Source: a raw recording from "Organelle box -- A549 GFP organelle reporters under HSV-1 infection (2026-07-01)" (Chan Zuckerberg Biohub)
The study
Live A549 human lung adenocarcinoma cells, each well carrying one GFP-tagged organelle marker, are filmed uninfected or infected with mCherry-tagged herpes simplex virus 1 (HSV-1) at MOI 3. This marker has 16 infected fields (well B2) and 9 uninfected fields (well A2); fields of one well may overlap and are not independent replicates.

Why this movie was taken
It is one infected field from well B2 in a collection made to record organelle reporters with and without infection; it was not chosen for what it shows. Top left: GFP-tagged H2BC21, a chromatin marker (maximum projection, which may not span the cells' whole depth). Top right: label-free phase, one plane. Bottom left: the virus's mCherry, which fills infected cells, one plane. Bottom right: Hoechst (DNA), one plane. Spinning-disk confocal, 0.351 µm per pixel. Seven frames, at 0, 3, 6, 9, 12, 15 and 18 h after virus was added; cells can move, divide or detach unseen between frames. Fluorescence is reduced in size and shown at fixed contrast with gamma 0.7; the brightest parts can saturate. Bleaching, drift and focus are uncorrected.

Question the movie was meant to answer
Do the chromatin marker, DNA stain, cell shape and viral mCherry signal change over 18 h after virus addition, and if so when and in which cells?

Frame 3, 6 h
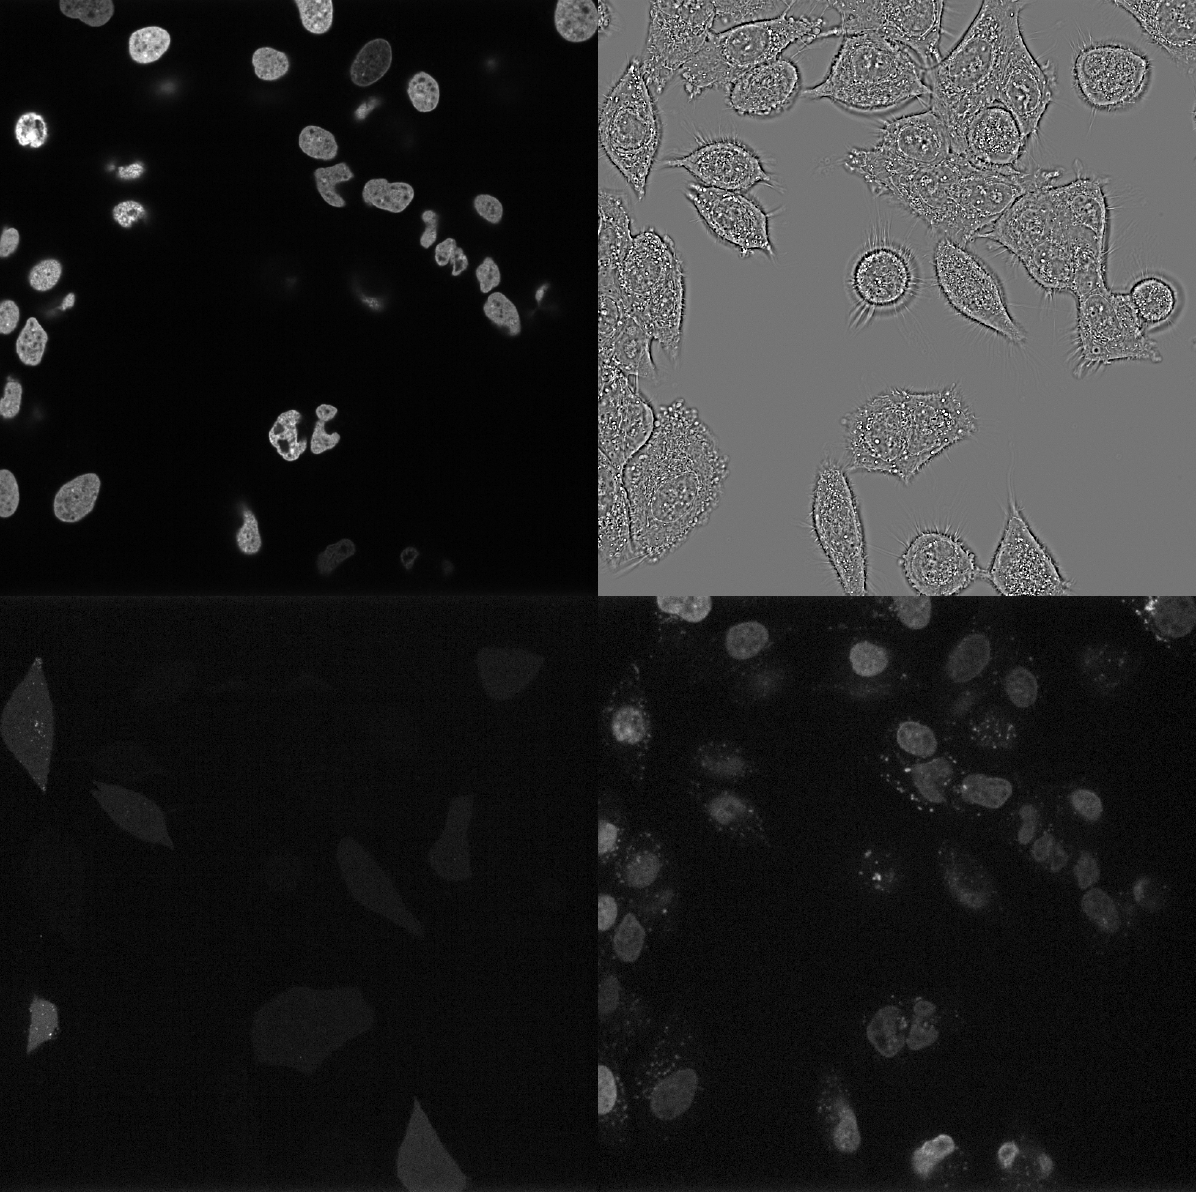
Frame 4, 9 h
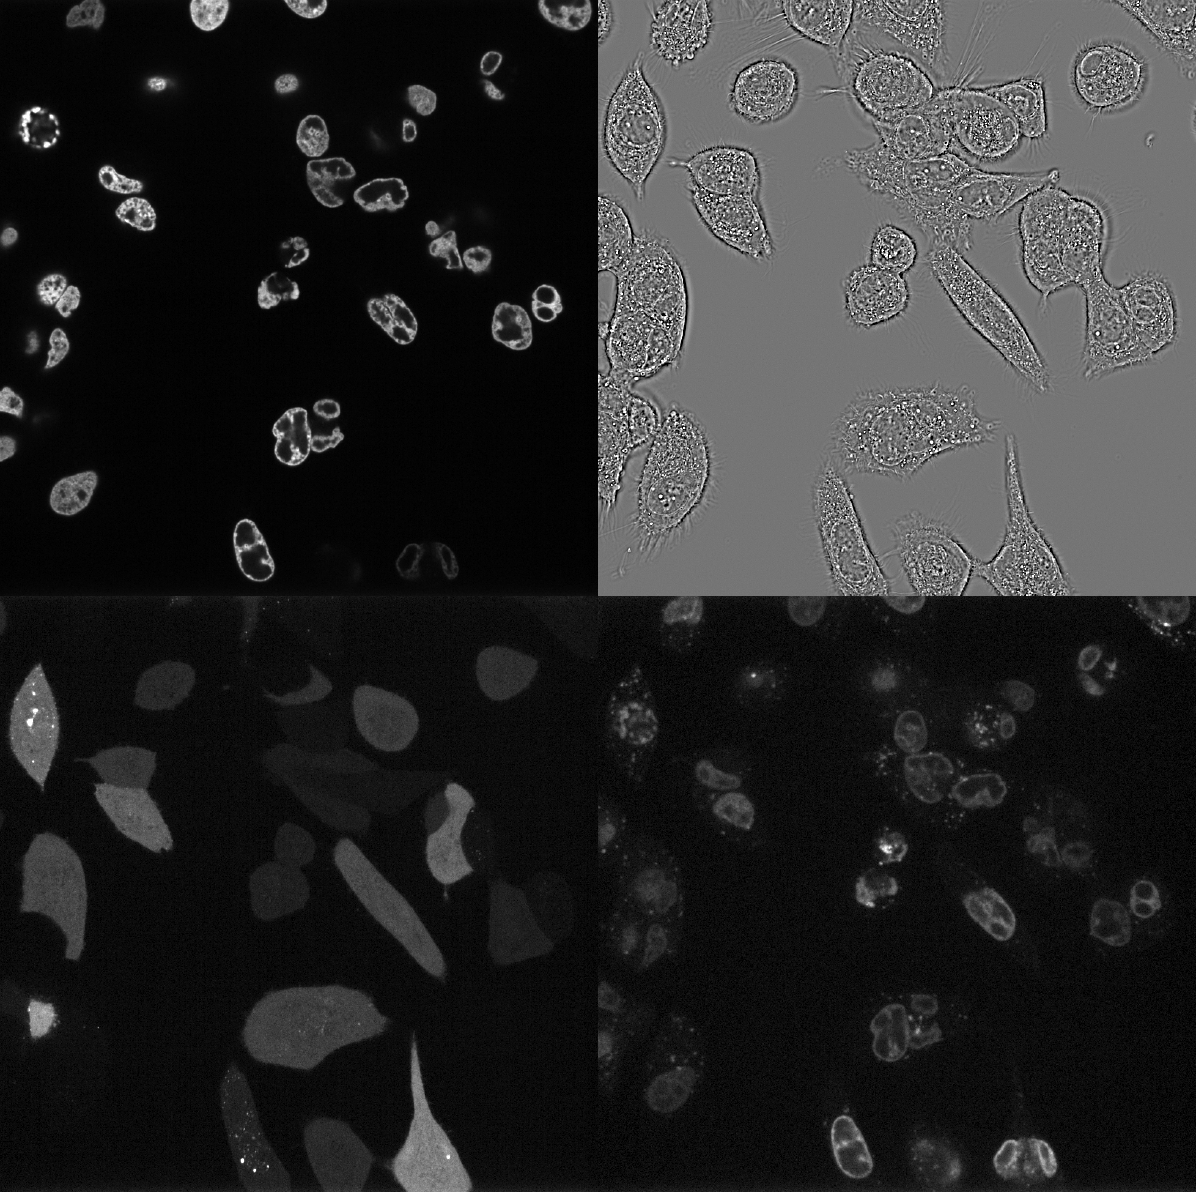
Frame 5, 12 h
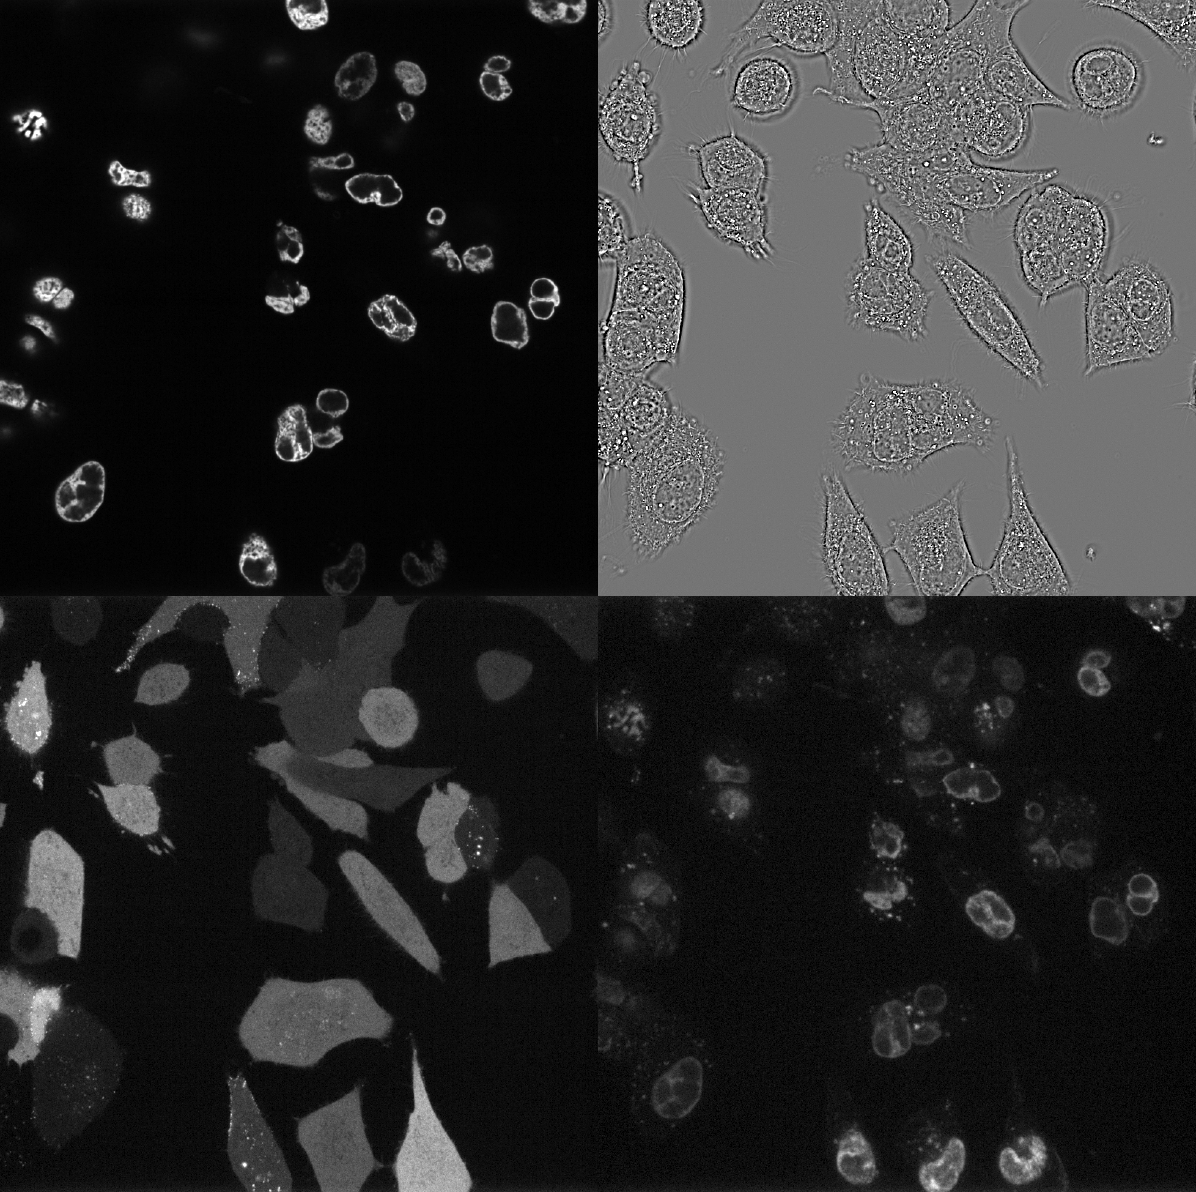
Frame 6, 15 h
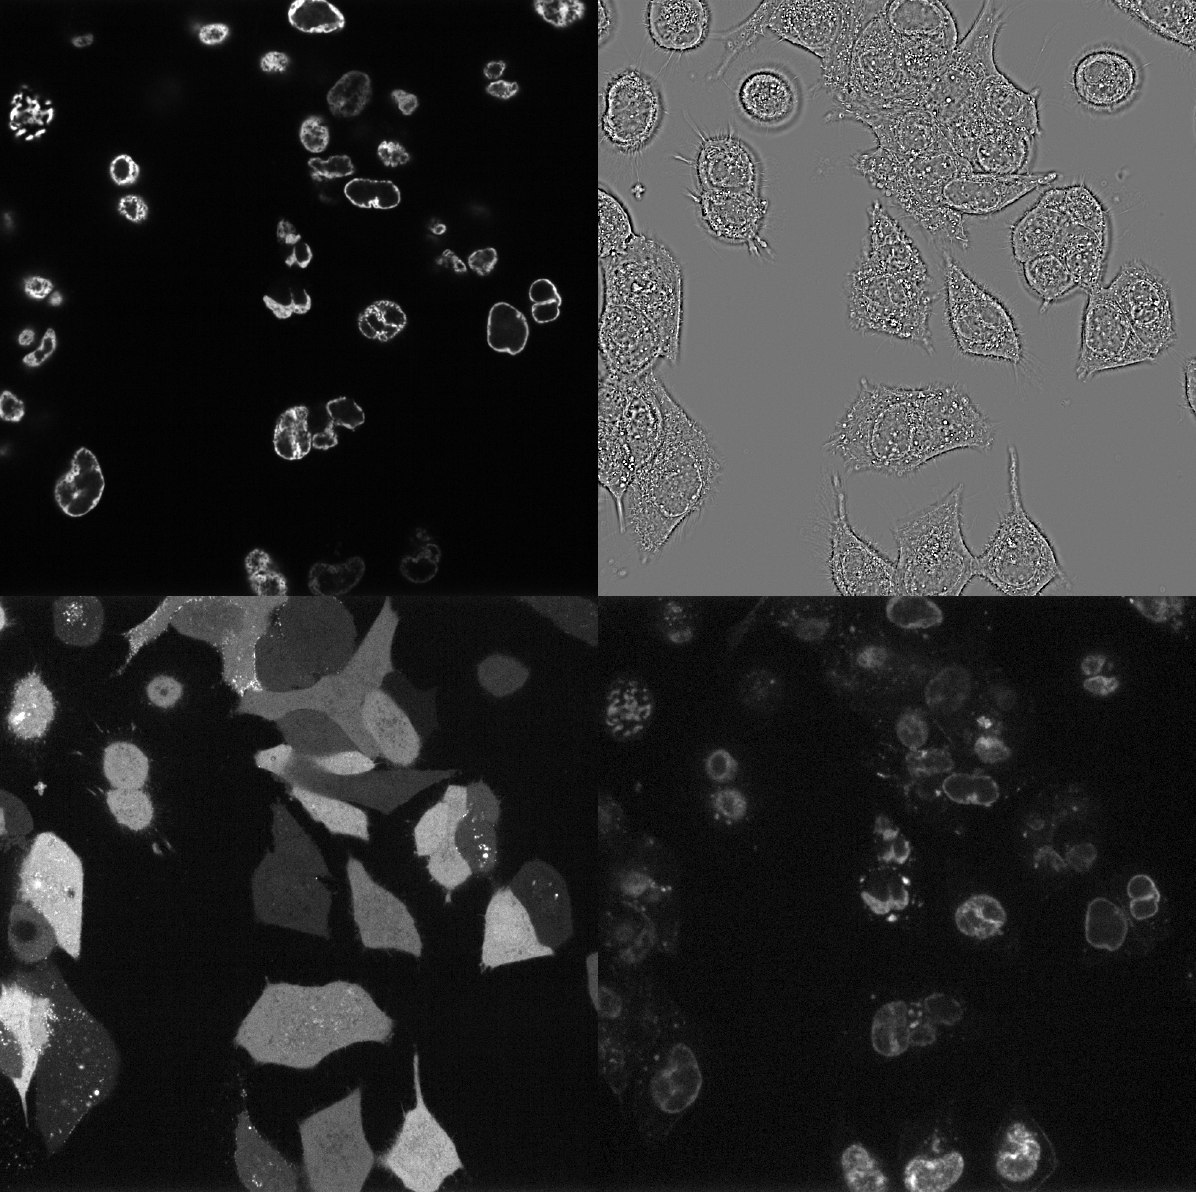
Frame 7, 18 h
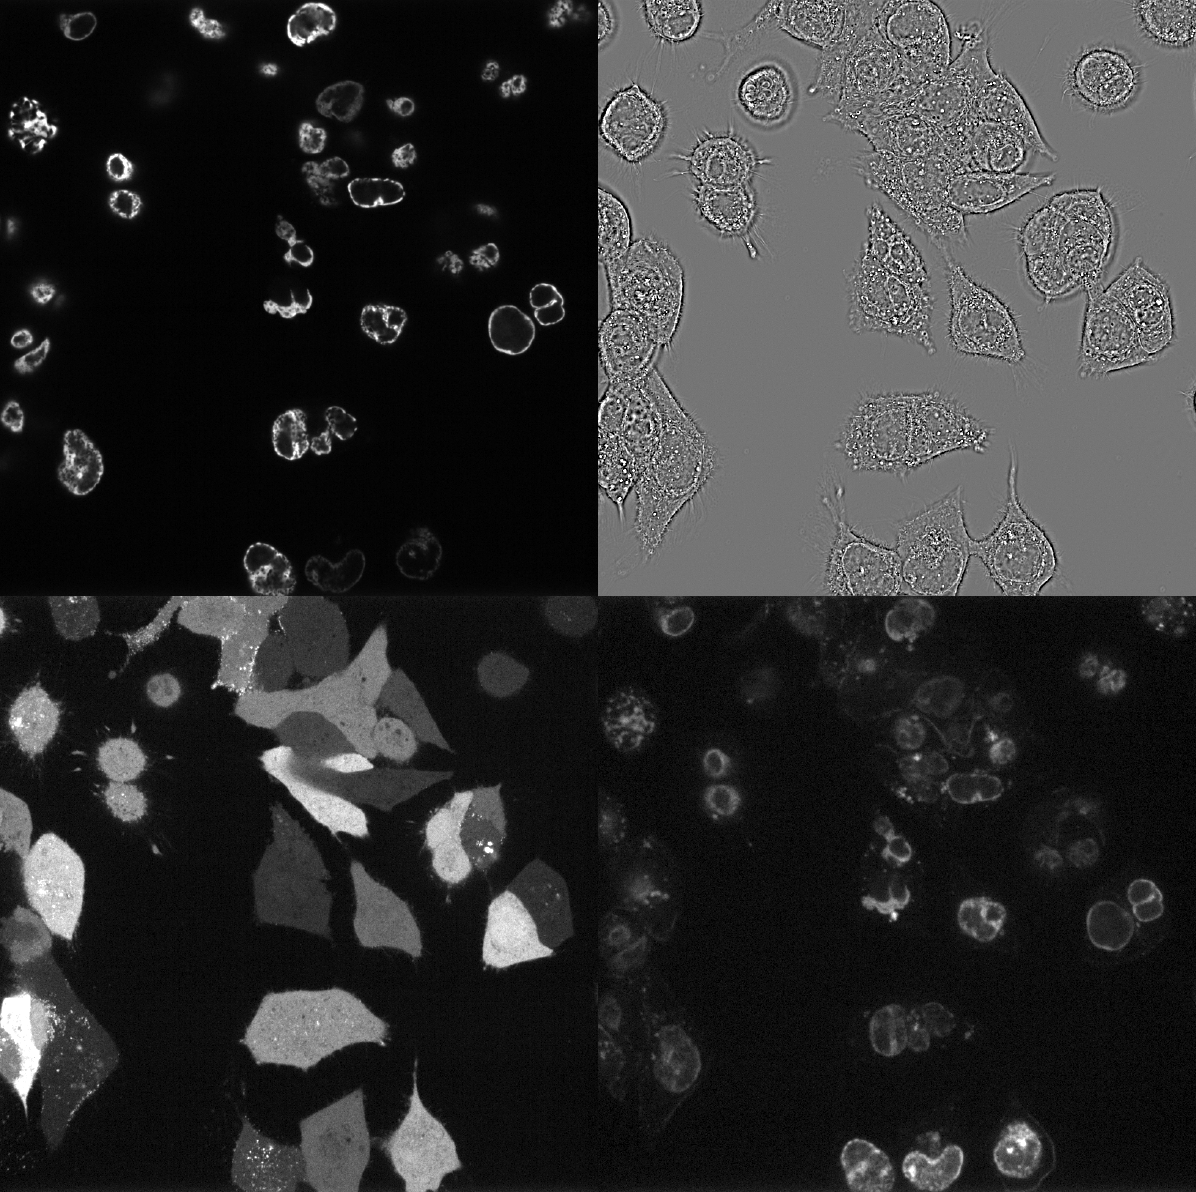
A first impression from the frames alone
Two nuclei apparently sharing one cytoplasm remodel chromatin differently. Seen: from 6 h one nucleus has large H2B-poor voids with dense rims, while its partner is folded into lobes. The two stay dissimilar to 18 h although mCherry is even across the outline. Inference: if this is one binucleate cell, both nuclei share the same cytoplasmic viral proteins, so the difference would point to nucleus-level control, such as how many genomes entered each nucleus or when replication began there. This is a natural internal control for cell-to-cell variation. Two tightly overlapped cells are not excluded.

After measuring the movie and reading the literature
Two nuclei, one infected outline, unequal chromatin loss
In one herpes-infected cell that appears to have two nuclei, the nuclei began losing chromatin from their interiors at different times and ended with different patterns, although the virus's red protein was equally bright over both.

Three tests this claim needs could not be run: a membrane marker to show one cell, a count of viral genomes per nucleus, and a viral DNA or ICP8 marker. The one population test available did not support it: at 15 and 18 h nuclei in one outline were more alike than other neighbours, though that set includes lobes of single nuclei.

As herpes simplex virus 1 copies its DNA, replication compartments push host chromatin to the nuclear edge (PMC6832731). Onset of viral expression varies by more than 3 h between cells (PMC5671993). A cell with two nuclei asks whether that variation belongs to the cell or to the nucleus.

One cell here, 1 of 1 checked by hand in the main movie, is a reasonable candidate. At 0 h its nuclei match in area, H2B and Hoechst. From 6 to 18 h viral mCherry over the two agrees within 3% and is flat across the outline. Phase shows a granular line between the nuclei at 18 h, so two matched sister cells remain possible.

The nuclei do differ. At 6 h voids fill 17% of the left nucleus and 1% of the right, at every cut-off tried. But the first reader's contrast, voids against lobes, holds only then. By 9 h both right lobes are hollow, and from 12 h the right nucleus is emptier (0.58 vs 0.38), with the caution that each cut-off is scaled to its own nucleus. What persists is pattern: chromatin bars divide the left nucleus, while the right has one ring per lobe. The right nucleus was indented at 0 h, and its own lobes differ at 9 h, so shape explains part of this.

The H2B panel is a maximum projection, which could fill voids in a folded nucleus; single-plane Hoechst looks similar but was not scored. Three-hour frames set the limit on any lag.

Voids stay at background in 2 of 2 uninfected movies. Of three other infected movies, one (B_2_0) has an even outline over three nuclei, two ringed and one speckled to 18 h; its outline grew from 3936 to 10027 pixels between 6 and 9 h, so late joining is a ready explanation. The other two were searched only automatically.

Best reading: separate onset in two nuclei of one cell, about 50%; cause untested. That variability lies within the nucleus is already argued from separate cells (PMC5671993). What is left as new is the within-cell comparison, in one cell. Ten searches of open papers found no such comparison.

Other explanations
1. Two tightly apposed sister cells, or sisters joined by a bridge, with matched infection (about 25%). For: granular line between the nuclei in phase at 18 h, equally readable as apposed nuclear rims; no membrane marker. Against: mCherry within 3% at five times with no step, while touching neighbours elsewhere show steps.
2. Nuclear shape alone (about 15%). For: R indented at 0 h, folds as the cell contracts by 6 h, its lobes differ. Against: does not by itself explain why R has no voids at 6 h.
3. Projection or focus hiding voids in R at 6 h (about 5%). For: a maximum projection fills voids, and a folded nucleus may be thicker. Against: single-plane Hoechst looks similar, though it was not scored for voids.
4. Fusion of two cells infected at different times (about 5% in the main cell, where mCherry is already even when first detected at 6 h; plausible in B_2_0).

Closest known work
Nearest: PMC5671993 (opened): onset of HSV-1 mCherry varies by more than 3 h between cells; synchronised nuclear entry does not help, and the authors place most variability in virus-host interactions within the nucleus. Same idea; compares separate cells. Left as new here: only a comparison of two nuclei inside one apparent cytoplasm, in one cell.
PMC5161387 (opened): number of genomes initiating replication varies between single cells and tracks mCherry; no binucleate or syncytium comparison in the passages returned.
PMC6546242 (opened): review; most compartments start from single genomes, few per cell, unequal in size within one nucleus, and they merge.
PMC6832731 (opened): compartment growth displaces H2B to the nuclear edge; no sister-nucleus comparison in the passages returned.
PMC13556964 (opened): HSV-1 syncytia review; nothing on unequal compartments between nuclei in the passages returned.
PMC5378911 (abstract only): chromatin marginalization.
PMC3269065 (could not be opened): compartments originate with single genomes, known only from its title in a reference list.

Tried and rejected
Population test: median void difference, same-outline vs other neighbours, 9 h 0.18 (n=2) vs 0.18 (n=35); 12 h 0.23 (8) vs 0.15 (57); 15 h 0.08 (10) vs 0.20 (62); 18 h 0.07 (7) vs 0.18 (65). At 15 and 18 h same-outline nuclei were more alike, which goes against independent control. Over all times 9 of 27 same-outline pair-frames differed by more than 0.20; these are repeated pairs, not independent. The automatic set includes lobes of one nucleus, e.g. (373,189), checked in a check, which biases it towards likeness, and most other pairs were not verified, so it decides nothing.
First segmentation merged L and R; replaced by a manual cut, corrected at 3 h. Because each cut-off is relative to that nucleus's own p90, and R's p90 fell (0.31 vs 0.52 at 18 h), the late crossover is less secure than the 6 h difference. R's late H2B loss (summed 179 vs 416 at 18 h) was not interpreted: depth and focus unknown.

